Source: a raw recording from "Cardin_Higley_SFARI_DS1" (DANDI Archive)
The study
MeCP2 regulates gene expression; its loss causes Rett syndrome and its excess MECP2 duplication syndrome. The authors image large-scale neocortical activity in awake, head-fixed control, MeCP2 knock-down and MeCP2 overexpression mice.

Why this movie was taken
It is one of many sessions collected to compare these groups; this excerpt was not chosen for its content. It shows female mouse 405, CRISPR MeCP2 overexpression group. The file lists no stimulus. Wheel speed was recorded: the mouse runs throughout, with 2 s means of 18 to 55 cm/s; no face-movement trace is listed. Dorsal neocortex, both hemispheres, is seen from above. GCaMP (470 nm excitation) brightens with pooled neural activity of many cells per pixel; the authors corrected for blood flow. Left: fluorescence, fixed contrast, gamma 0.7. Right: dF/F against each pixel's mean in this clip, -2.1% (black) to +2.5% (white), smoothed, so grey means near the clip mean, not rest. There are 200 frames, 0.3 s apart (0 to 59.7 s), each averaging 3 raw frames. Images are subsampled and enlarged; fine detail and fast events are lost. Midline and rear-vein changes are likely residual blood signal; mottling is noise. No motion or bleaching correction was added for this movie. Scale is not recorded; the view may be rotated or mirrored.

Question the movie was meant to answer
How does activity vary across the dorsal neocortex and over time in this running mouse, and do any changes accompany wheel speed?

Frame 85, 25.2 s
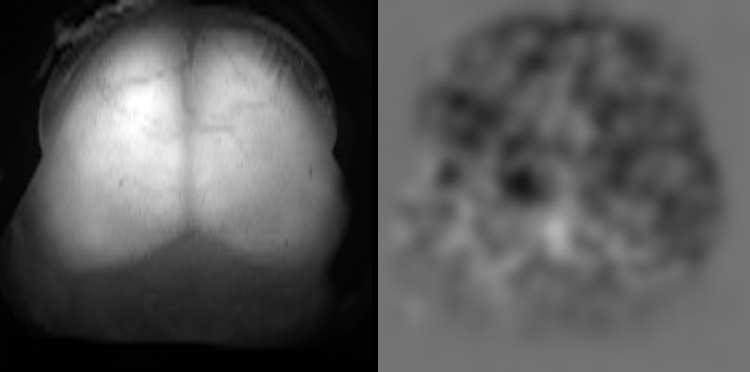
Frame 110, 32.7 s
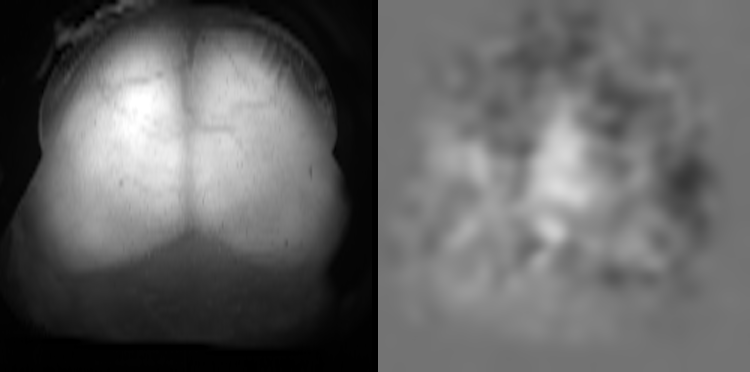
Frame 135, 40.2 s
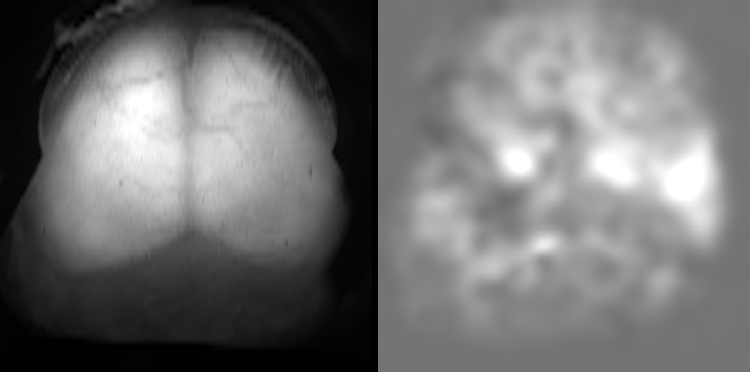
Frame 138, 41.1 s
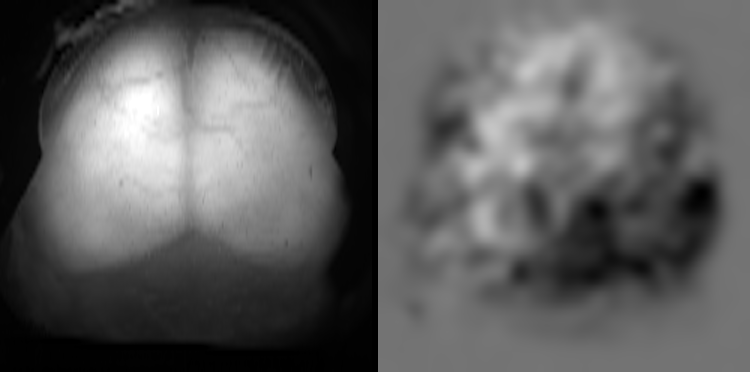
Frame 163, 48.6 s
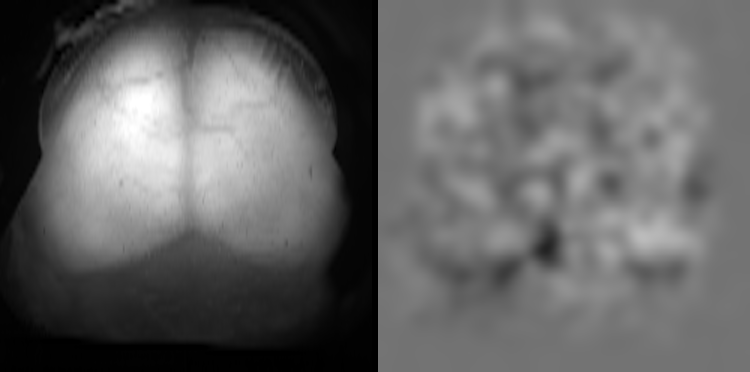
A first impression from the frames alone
Paired lateral cortical patches recur about every two seconds. Seen: matching compact lateral patches appear at 35.1-35.4, 37.5-37.8 and 39.6-39.9 s, so starts are 2.4 and 2.1 s apart, with a weak return at 49.5 s. At 37.5 s both are bright while posterior cortex is low, unlike the vein-linked rises. Earlier bursts favoured medial or posterior cortex. Inference: a repeated bilateral sensory or motor event (whisking bout, orofacial movement, running noise) may drive them. Three strong events cannot prove a rhythm. Jaw muscle or edge movement beside the window is a real alternative.

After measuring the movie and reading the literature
Three brief paired flashes in likely hearing cortex
In one minute from one running mouse, two matching spots far out on the left and right of its cortex, most likely in or near the hearing areas, lit up together three times within five seconds, but nothing recorded tells us what set them off and three events do not make a rhythm.

What cannot be tested here comes first: there is no reference channel, sound record, face trace or atlas for this session, so the cause and the exact area stay open. Everything below rests on three strong events in one minute of one mouse.

The first reader saw something real. A compact patch far out on each side of the cortex brightens at 35.1, 37.5 and 39.6 s, for about two frames each, at nearly the same mirrored places, by about 0.5-2% and above its neighbours on both sides together. Shifting one side in time never gives as many bilateral frames (6 against at most 2). Of 88 mirrored region pairs this one has the highest bilateral z, though a near-midline pair comes close and some midline and rear pairs match it in absolute size. A weaker, lopsided return comes at 49.5 s.

Is it cortex? The worry was muscle or edge movement. Local shifts measured at each patch predict at most about 0.2% change, mostly of the wrong sign, where 0.6-2.1% is seen; test shifts were recovered. The signal peaks inside the tissue and fades outward. Blood is the stronger remaining doubt: the vein band darkens in most of the same frames, but the patches last one or two frames and follow no vessel. Averaging and line-skipping could blur timing and size but not create paired patches; the unsmoothed left panel shows them too.

Position best fits auditory cortex or its neighbours (inference), with nearby whisker areas as the main rival. Medial parietal cortex rises relative to the whole-cortex mean with the patches in 3 of 3 events, but clearly strongly and later in only one. So I claim co-activation, not spread.

'Recur about every two seconds' is not supported. There are two intervals; such similarity arises about 7% of the time, tested after looking, and the rest of the clip shows no such period. Running speed is no guide either: r = 0.27 over 30 bins. The mouse runs all minute, and patches appear only here.

Zero of five other movies repeat the series, including another session of this mouse; two show a weak single look-alike at rest. A genotype effect cannot be judged.

Nearest in print is a running-related auditory spot in one-hemisphere voltage imaging (PMC5883328); bilateral ongoing activity is also known, as are twitch- or sound-linked auditory responses. I read this as a real but unexplained short train of bilateral, auditory-like activation: a new case of a known kind. Telling room noise from self-made sound or a twitch needs the raw 10 Hz data, the reference channel, and a microphone or face video.

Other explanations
1. Residual blood signal or over-correction (about 12%). For: the vein band darkens in most event frames, strongest in event 3, and no reference channel can be checked. Against: 1-2 frame duration, no vessel shape, equally large vein swings without patches.
2. Jaw muscle or edge movement (about 7%). For: near the edge, bilateral, and one event frame (133) has a left local shift of z 2.6. Against: that shift predicts -0.21%, the wrong sign, against +1.71%; inward peak. Movement below the resolution of the texture, or autofluorescence change in tissue over the bone, is not fully excluded.
3. Barrel or secondary somatosensory cortex driven by whisking (about 20-25% of the neural reading). For: adjacent, no atlas; mouse 407 shows bilateral lateral spots near a stop-and-restart. Against: those are more medial and anterior.
4. Chance from mottle: rejected.
5. A 2 s rhythm or stepping link: unsupported; 2 intervals.
6. MeCP2 overexpression effect: untestable; one clip of one mouse, and absent in the other three overexpression movies.
7. Processing: averaging 3 raw frames, taking every 4th line, interpolation and smoothing could blur size, hide sub-0.3 s timing and alter apparent intervals by one frame. They do not create mirror-placed signals limited to these frames, and the left panel, which lacks the smoothing, shows them too. dF/F against the clip mean sets the zero, not the contrast with neighbours. The 60 s excerpt of a roughly 46 min session means neither frequency nor regularity can be judged.

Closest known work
Nearest: PMC5883328 (Shimaoka 2018, opened at passages). Voltage widefield in running mice; auditory cortex depolarises then hyperpolarises with locomotion, and air puffs to the whiskers also drive it. Same: auditory cortex as a distinct lateral widefield spot with its own running-related signal. Differs: one hemisphere, filters fitted to speed, no discrete bilateral flashes. Left as new: only the short series of paired flashes with no listed stimulus, in one mouse.
PMC6510533 (Shimaoka 2019, opened at passages): ongoing widefield activity is largely bilateral, citing Mohajerani 2010. Same: mirror-paired ongoing events. Differs: no auditory series in the passages read.
PMC13326863 (2026, opened at passages): spontaneous and sound-triggered whisking modulate auditory cortex cells. Same: plausible trigger. Differs: activity measured by two-photon, locomotion mostly excluded.
PMC10499203 (opened at passages): auditory cortex ongoing activity tracks running speed. Differs: cellular, no bilateral events.
PMC6515258 (opened at passages): MECP2-TG auditory cortex responds atypically to sound. Differs: electrophysiology, evoked tones and noise.
PMC9905016 (abstract only): sound-evoked V1 activity is predicted by small body movements.

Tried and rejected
Rigid motion and local motion at each patch: too small and mostly of the wrong sign. Chance left-right coincidence: excluded. Regular 2 s period: not supported. Wheel speed: r = 0.27 over 30 bins. Parietal spots following the patches: holds in 1 of 3 events, so narrowed to co-activation.
Copies elsewhere: the first detector found none. High-passed hits in mice 407, 104 and 106 were, on viewing, mostly global darkening with spared edges, midline/vein or edge changes. Template scores in other movies reach 0.59-0.66 and overlap the lower leave-one-out scores (0.62-0.78), so weak copies are not excluded by the template alone.

